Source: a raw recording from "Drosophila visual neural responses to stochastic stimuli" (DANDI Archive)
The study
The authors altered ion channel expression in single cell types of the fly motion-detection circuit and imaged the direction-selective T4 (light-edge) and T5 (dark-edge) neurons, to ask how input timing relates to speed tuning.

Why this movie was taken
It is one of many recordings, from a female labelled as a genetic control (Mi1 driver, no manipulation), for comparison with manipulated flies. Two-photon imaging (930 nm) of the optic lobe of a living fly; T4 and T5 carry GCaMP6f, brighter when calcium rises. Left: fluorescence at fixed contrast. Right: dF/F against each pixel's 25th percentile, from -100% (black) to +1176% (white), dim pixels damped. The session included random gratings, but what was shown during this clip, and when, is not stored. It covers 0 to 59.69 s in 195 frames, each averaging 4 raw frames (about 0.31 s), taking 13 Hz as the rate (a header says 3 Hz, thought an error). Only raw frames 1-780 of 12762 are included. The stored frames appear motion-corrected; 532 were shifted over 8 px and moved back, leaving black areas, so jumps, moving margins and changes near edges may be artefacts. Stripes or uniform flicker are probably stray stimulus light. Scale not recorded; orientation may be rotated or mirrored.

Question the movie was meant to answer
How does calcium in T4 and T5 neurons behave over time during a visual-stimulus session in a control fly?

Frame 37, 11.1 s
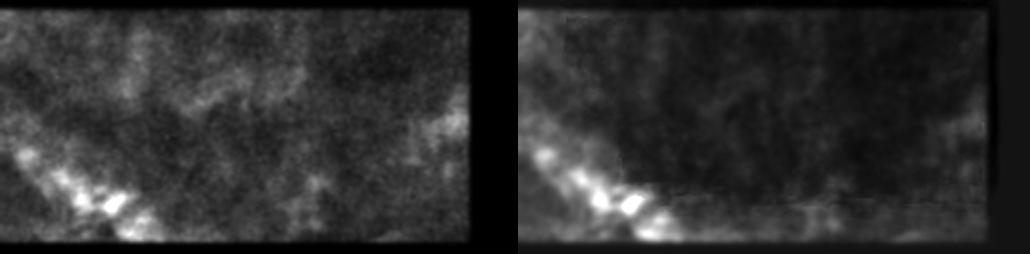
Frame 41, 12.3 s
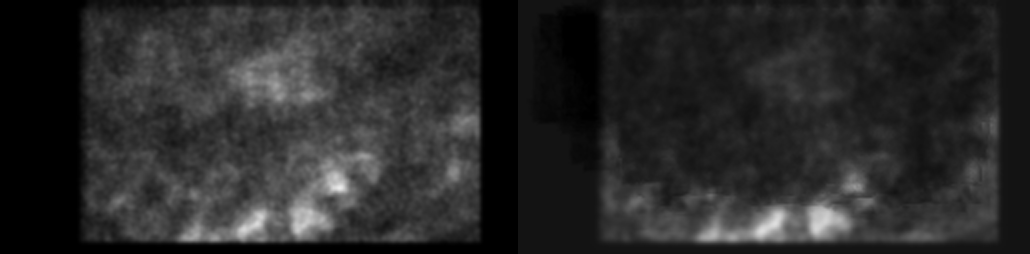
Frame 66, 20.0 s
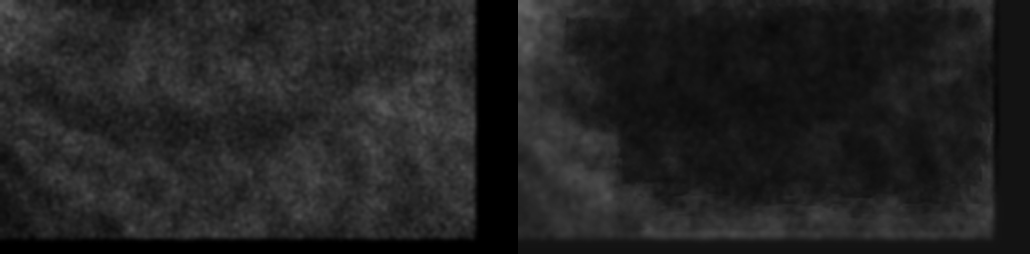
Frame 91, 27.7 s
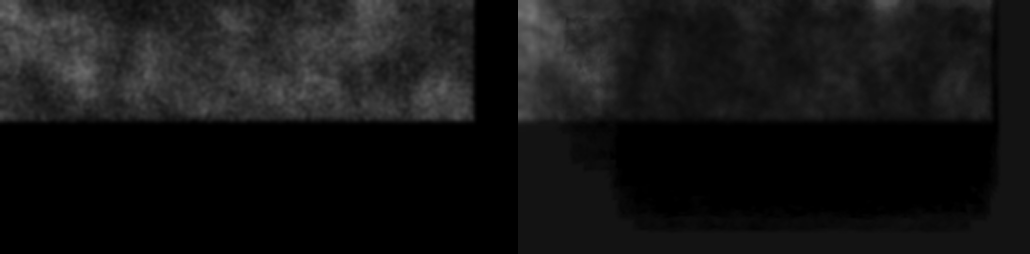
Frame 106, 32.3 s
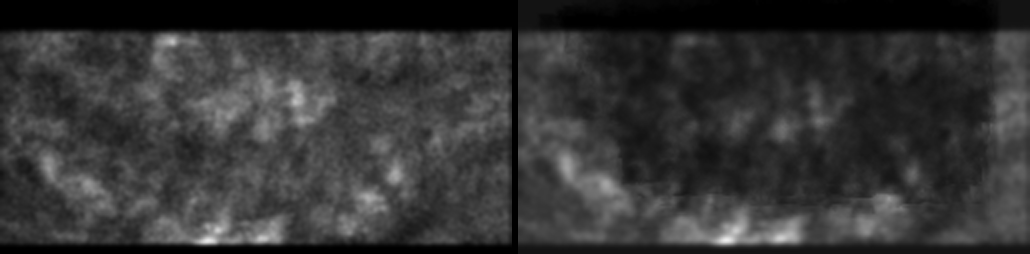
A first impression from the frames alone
Opposite travel orders use different parallel rows. Seen: passes at 10.8 to 12.6 s and 22.8 to 24.6 s fill the outer row in one order. Passes at 33.2 to 35.7 s and 45.5 to 47.4 s fill a row just inside in the reverse order, and the 59.4 s restart returns to the outer row. Established: T4/T5 subtypes with different preferred directions end in different lobula plate layers. Inference: these are two adjacent layers of opposite preference, so direction can be read without a stimulus log. Large shifts during the reverse passes make the row offset the weak point.

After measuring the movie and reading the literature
Opposite sweeps light up different neighbouring layers
In 5 of 6 fly recordings, activity sweeping one way along the motion-detecting nerve endings is strongest in one thin layer, and sweeping the other way it is strongest in the layer beside it; this matches the known map of motion direction, although what the flies were shown is not recorded.

T4 and T5 are the fly's first direction-selective neurons; their axon terminals form four lobula plate layers, with opposite directions in adjacent layers (review). The reader proposed that two neighbouring rows here are such a pair.

What cannot be tested comes first. No stimulus log is stored, so true direction, edge polarity and the layers' names are unknown. Three results also go against a clean story. Recording 2239 shows no consistent split although it is steady. In the main movie, the 33-36 s pass is inner at its brightest but its tail, frames 115-117, is strongest in the outer row. Sweep order is not significant in 5 of 20 passes in the other flies.

The brain did move: early and late quiet images are 17 half-scale pixels apart. After registration, good to about two pixels, two resting rows lie about 20 pixels apart. Passes in opposite directions differ by medians of 18 to 23 pixels, passes in the same direction by 0 to 2. Without registration the offset is larger, so drift exaggerates it and registration does not create it. Of four passes and one two-frame restart, four events are clean and one is partly so. The restart returns to the outer row, which argues against slow drift, though on a single event.

Other flies decide it. Bursts fall in the same four windows in 6 of 6 movies, so the timing is set by the session. In 4 of 5 other movies, left-to-right sweeps peak 15 to 27 pixels outside right-to-left ones in the stored frames without re-registration, while quiet images shift by half a pixel or less. Most active pixels, 84 to 93%, keep their preferred sweep from the first pair of passes to the second. One of these four is a CT1 cacophony RNAi fly; the other RNAi fly is 2239, so nothing follows about the manipulation.

Could processing cause this? Averaging four raw frames blurs fast sweeps and superimposes shifted frames, which can mix rows, as it may in the 33-36 s tail, and it weakens the 45-47 s pass. It cannot place opposite sweeps on different rows in flies that hardly move. The excerpt, the first minute only, leaves direction confounded with time except at the restart.

Seen: different neighbouring rows for opposite sweeps in 5 of 6 movies. Inferred: opposite-preference lobula plate layers driven by moving edges or bars, like the opening used in another T4/T5 study. The source paper could not be opened. This is the known layer map; only the log-free readout is left as new, and it is a practical point.

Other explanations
1. Motion or registration artefact (about 3%). For: 34 display px drift between epochs, low scores on some frames. Against: in 2203, 2313, 2438 and 3225 the early and late quiet images agree within 0.5 px, and the split is present without re-registration.
2. Change with time, such as focus or adaptation (about 3%). For: both left-to-right passes precede both right-to-left passes in every movie, so direction and time are confounded. Against: the restart at 59.4 s returns to the outer row, but this is one event of two frames in one movie; quiet images in 2203, 2438 and 3225 correlate 0.96-0.99 early to late (2313 only 0.79).
3. Rows sort edge polarity or T4 against T5 (about 3%). For: polarity is not stored. Against: T4 and T5 lines gave the same layer maps in the published work (review). Not excluded by these movies.
4. Spontaneous waves (under 1%). Against: the same windows in 6 of 6 movies.

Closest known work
PMC7069908 (opened at matching passages), nearest: a review reporting Maisak et al. 2013, calcium imaging of T4/T5 with a different direction in each lobula plate layer, adjacent layers representing opposite directions. Same: cells, method, adjacent opposite layers. Differs: known gratings, not direction inferred from sweep order without a log. What is left as new: only that practical use.
PMC5047565 (opened at matching passages): T4/T5 terminals activated in specific sublayers by four grating directions. Differs: aim is diagonal motion.
PMC13211874 (opened at matching passages): its T4/T5 recordings always began with ON and OFF edges in four directions to pick ROIs. Same: the kind of opening inferred here. Differs: another study, 20 deg/s.
PMC6797552 (opened at matching passages): T4 path and retinotopy of the second optic chiasm; anatomy only.
PMC9474608 (source paper): could not be opened.

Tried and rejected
Registration to the clip median hit its shift limit and blended two displaced epochs; replaced by separate quiet templates. Phase-correlation registration of 2313 and 3225 failed on some frames (shift spread over 20 px) and spoilt means in a check (2313, second left-to-right pass: -3 and -6, medians 13 and 17). Repeating without registration gave 20 and 19, but only 63-68% of columns outward there. Whole-arc kymographs are unreliable on the right flank and across gaps.

